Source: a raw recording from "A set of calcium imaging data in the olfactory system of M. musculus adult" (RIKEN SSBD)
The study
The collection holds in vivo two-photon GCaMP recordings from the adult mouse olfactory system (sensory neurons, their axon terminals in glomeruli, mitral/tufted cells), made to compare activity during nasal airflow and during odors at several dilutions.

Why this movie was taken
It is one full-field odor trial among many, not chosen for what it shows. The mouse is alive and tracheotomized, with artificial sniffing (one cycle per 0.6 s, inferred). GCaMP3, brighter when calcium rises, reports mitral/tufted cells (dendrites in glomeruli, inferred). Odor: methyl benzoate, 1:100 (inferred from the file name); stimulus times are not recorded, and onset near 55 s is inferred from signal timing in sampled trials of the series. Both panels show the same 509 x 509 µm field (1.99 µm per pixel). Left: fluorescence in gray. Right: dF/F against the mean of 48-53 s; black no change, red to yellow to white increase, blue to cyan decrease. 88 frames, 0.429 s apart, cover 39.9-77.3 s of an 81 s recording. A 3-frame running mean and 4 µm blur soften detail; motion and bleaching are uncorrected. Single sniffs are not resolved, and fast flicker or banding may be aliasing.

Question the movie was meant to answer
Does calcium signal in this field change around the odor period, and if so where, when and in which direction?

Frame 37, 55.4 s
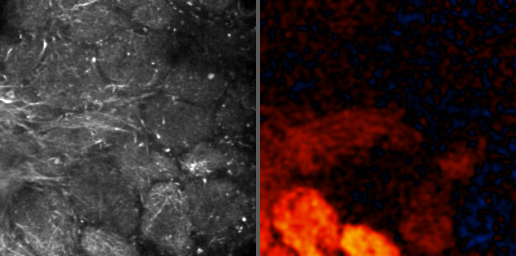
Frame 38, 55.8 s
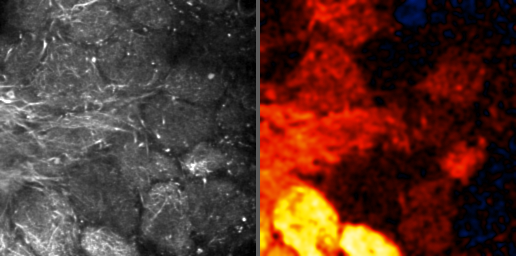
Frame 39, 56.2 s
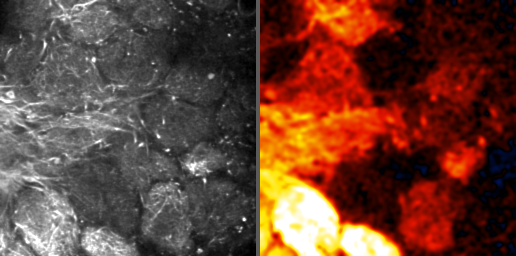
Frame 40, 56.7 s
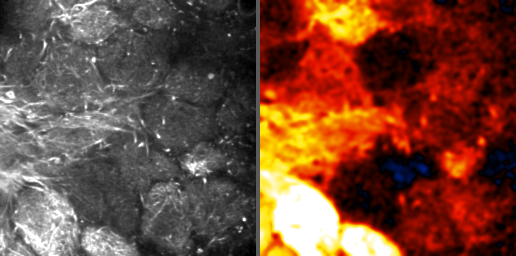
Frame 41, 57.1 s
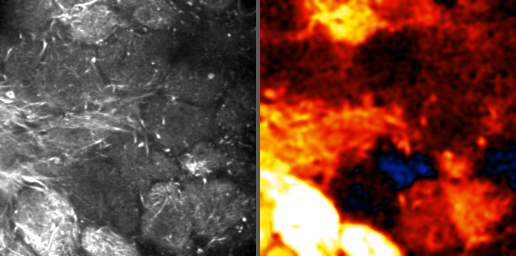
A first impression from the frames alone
A small glomerulus shows a multiphase response: dip, weak on-rise, off-burst, then strong undershoot. The frames show it low at 55.8 s while neighbours rise, weakly raised around 56.7-57.1 s, near or below reference in the later odor period, bright at 68.7 s and clearly below reference from 70.4 s to the end. The off-burst follows the collapse of the leading pair and reverses within about two seconds. Rebound from inhibition, removal of presynaptic inhibition followed by fatigue, or a trace change in odor delivery are possible (inference). It also dipped before odor (41.6, 45.1, 51.5, 53.7 s), so it is active at rest and has room to be suppressed. The notes report the off-rise and reversal in two repeat trials.

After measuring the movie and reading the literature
Small brain unit flares, then dims after odor
In one mouse smelling methyl benzoate, one small odor-processing unit flared briefly as its strongly responding neighbours switched off, then stayed dimmer than before the odor until the clip ended, in all three trials examined (one field, one odor; cause untested).

The experiments that would tell causes apart (odor duration, air-only switching, dilution, input imaging, GABA block) are missing from the movies offered. What follows is a repeatable response of one glomerulus in one field, with its mechanism untested.

As the two strongest glomeruli collapse near 68 s, a small glomerulus at the upper edge flares to 27-33% above its pre-odor level, in 3 of 3 trials. It crosses zero at 69.5-70.0 s, falls to 27-32% below the pre-odor level, and has partly recovered, to 14-20% below, when the clip ends. After subtracting the left, lower or right surround, the burst step is 14-22% in 9 of 9 comparisons, above every equivalent pre-odor step. The maps show a glomerular outline. Image shift stays within 0.2 pixel, and a longer baseline gives the same result. Averaging could blur the timing but could not make opposite signs within one outline.

The burst is half-risen within 0.16 s of the leader's half-fall in each trial. The one early trial differs by only 0.3 s, less than a frame, so stimulus locking is supported, not proved.

Several measurements go against the original description. The onset dip reads -7, +10 and -2%, so it is not established. The on-rise is not weak, peaking at 37-56%, but in the main trial it exceeds the ring by at most 7%, and its sign depends on the ring side. During later odor the glomerulus averages 1-9% above reference, so rebound from suppression is not demonstrated. The surround brightens somewhat at offset too, and in the main trial B ends only 3% above its right side.

It is also not alone. Of 17 hand-placed regions, 4 burst in 3 of 3 trials; only B and its larger neighbour, more weakly, also undershoot. Scattered light from B into that neighbour was not excluded.

Release from inhibition as strong neighbours fall silent fits. A preference for the lower concentrations met as odor clears is nearly as likely, since non-monotonic glomeruli are common. Inherited sensory-input dynamics and an airflow transient remain open.

Offset responses are already known in mitral cells (the nearest paper) and in juxtaglomerular neurons, where duration was varied. What I did not find, in passages read, is the burst-then-undershoot sequence of a whole mitral/tufted glomerulus. The record has no paper text, the source was not found, and its Figure S4 may plot these trials. I score it as a new case of a known kind.

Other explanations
(a) Falling-concentration window: B prefers lower concentration and fires again as odor clears. About 30%. FOR: non-monotonic M/T glomeruli are common (PMC11908152); B has onset and offset transients. AGAINST: at onset B peaks when the leader is near its maximum, though adaptation and indicator lag could break the symmetry.
(b) Sensory-neuron rebound or suppression inherited by M/T cells. About 20%. FOR: suppressive M/T signals nearly always match suppressed glutamate input (PMC8059884). AGAINST: no plateau below reference; input not imaged.
(c) Airflow transient at valve switching exciting airflow-sensitive glomeruli. About 10%. FOR: 4 of 17 ROIs burst at the same time. AGAINST: the other 13 do not do so reliably. Not excluded.
(d) Motion, focus or display artefact. Under 3%: shift <=0.2 px, gray-panel measurement, repeats; slow axial drift was not measured directly.
(e) Out-of-focus neighbour light: explains part of the on-rise and adds to the burst, but the burst survives each surround's subtraction.
(f) Bleaching: the undershoot is abrupt, localized and partly reverses. A general late decline of a few percent exists elsewhere, much smaller than B's.
(g) Processing: the 3-frame mean and blur widen and lower a brief burst and blur its timing by about a frame; they cannot create a burst and opposite undershoot confined to one outline. The baseline choice matters little. The unsubtracted detector offset biases dF/F size, not sign. The excerpt ends at 77.3 s, so full recovery is unseen.

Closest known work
Nearest: PMC4219419 (passages opened): mitral cells 'occasionally showed off-responses', none detected in almost 1000 tufted cell-odor pairs. Same: offset responses in bulb output cells. Differs: single cells; no burst-then-undershoot in passages read. Left as new: the sequence at the scale of a whole M/T glomerulus, in one field.
PMC3578271 (opened): juxtaglomerular neurons with OFF calcium responses that follow offset when duration is changed. Same: offset locking, with the decisive duration test. Differs: interneuron class, short pulses.
PMC11908152 (opened): M/T glomeruli with non-monotonic concentration responses explained by inhibition. Differs: during-odor amplitude; no offset bursts in passages read.
PMC8059884 (opened): M/T excitation and suppression largely mirrored in glutamate input. Differs: short odor; no off-burst in passages read.
PMC3610170 (opened): apparent offset responses in awake mice can come from sniff bursts; here sniffing is inferred to be artificial.
PMC8127944 (opened): M/T glomeruli during plumes; onset and offset excluded from its correlation.
PMC5719977 (opened): mitral adaptation to odor backgrounds; no off-burst found in passages.
PMC8474650 (opened): bulb adaptation; no match for offset or undershoot terms.

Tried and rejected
Whole-frame and local shift: no motion cause. Movies compared: not duplicates. Onset dip tested as z-score and frame step: not distinguishable in main, opposite in movie 9, suggestive in movie 8. On-rise against three ring sides: sign depends on side. Burst against three surrounds and pre-odor steps: survives 9 of 9. Longer baseline: same result. My earlier 0.95-0.96 trial correlation was inflated by the shared on-rise; ring-subtracted values replace it. Simple concentration window: asymmetric, not excluded. Two last searches returned nothing because the quota was spent.

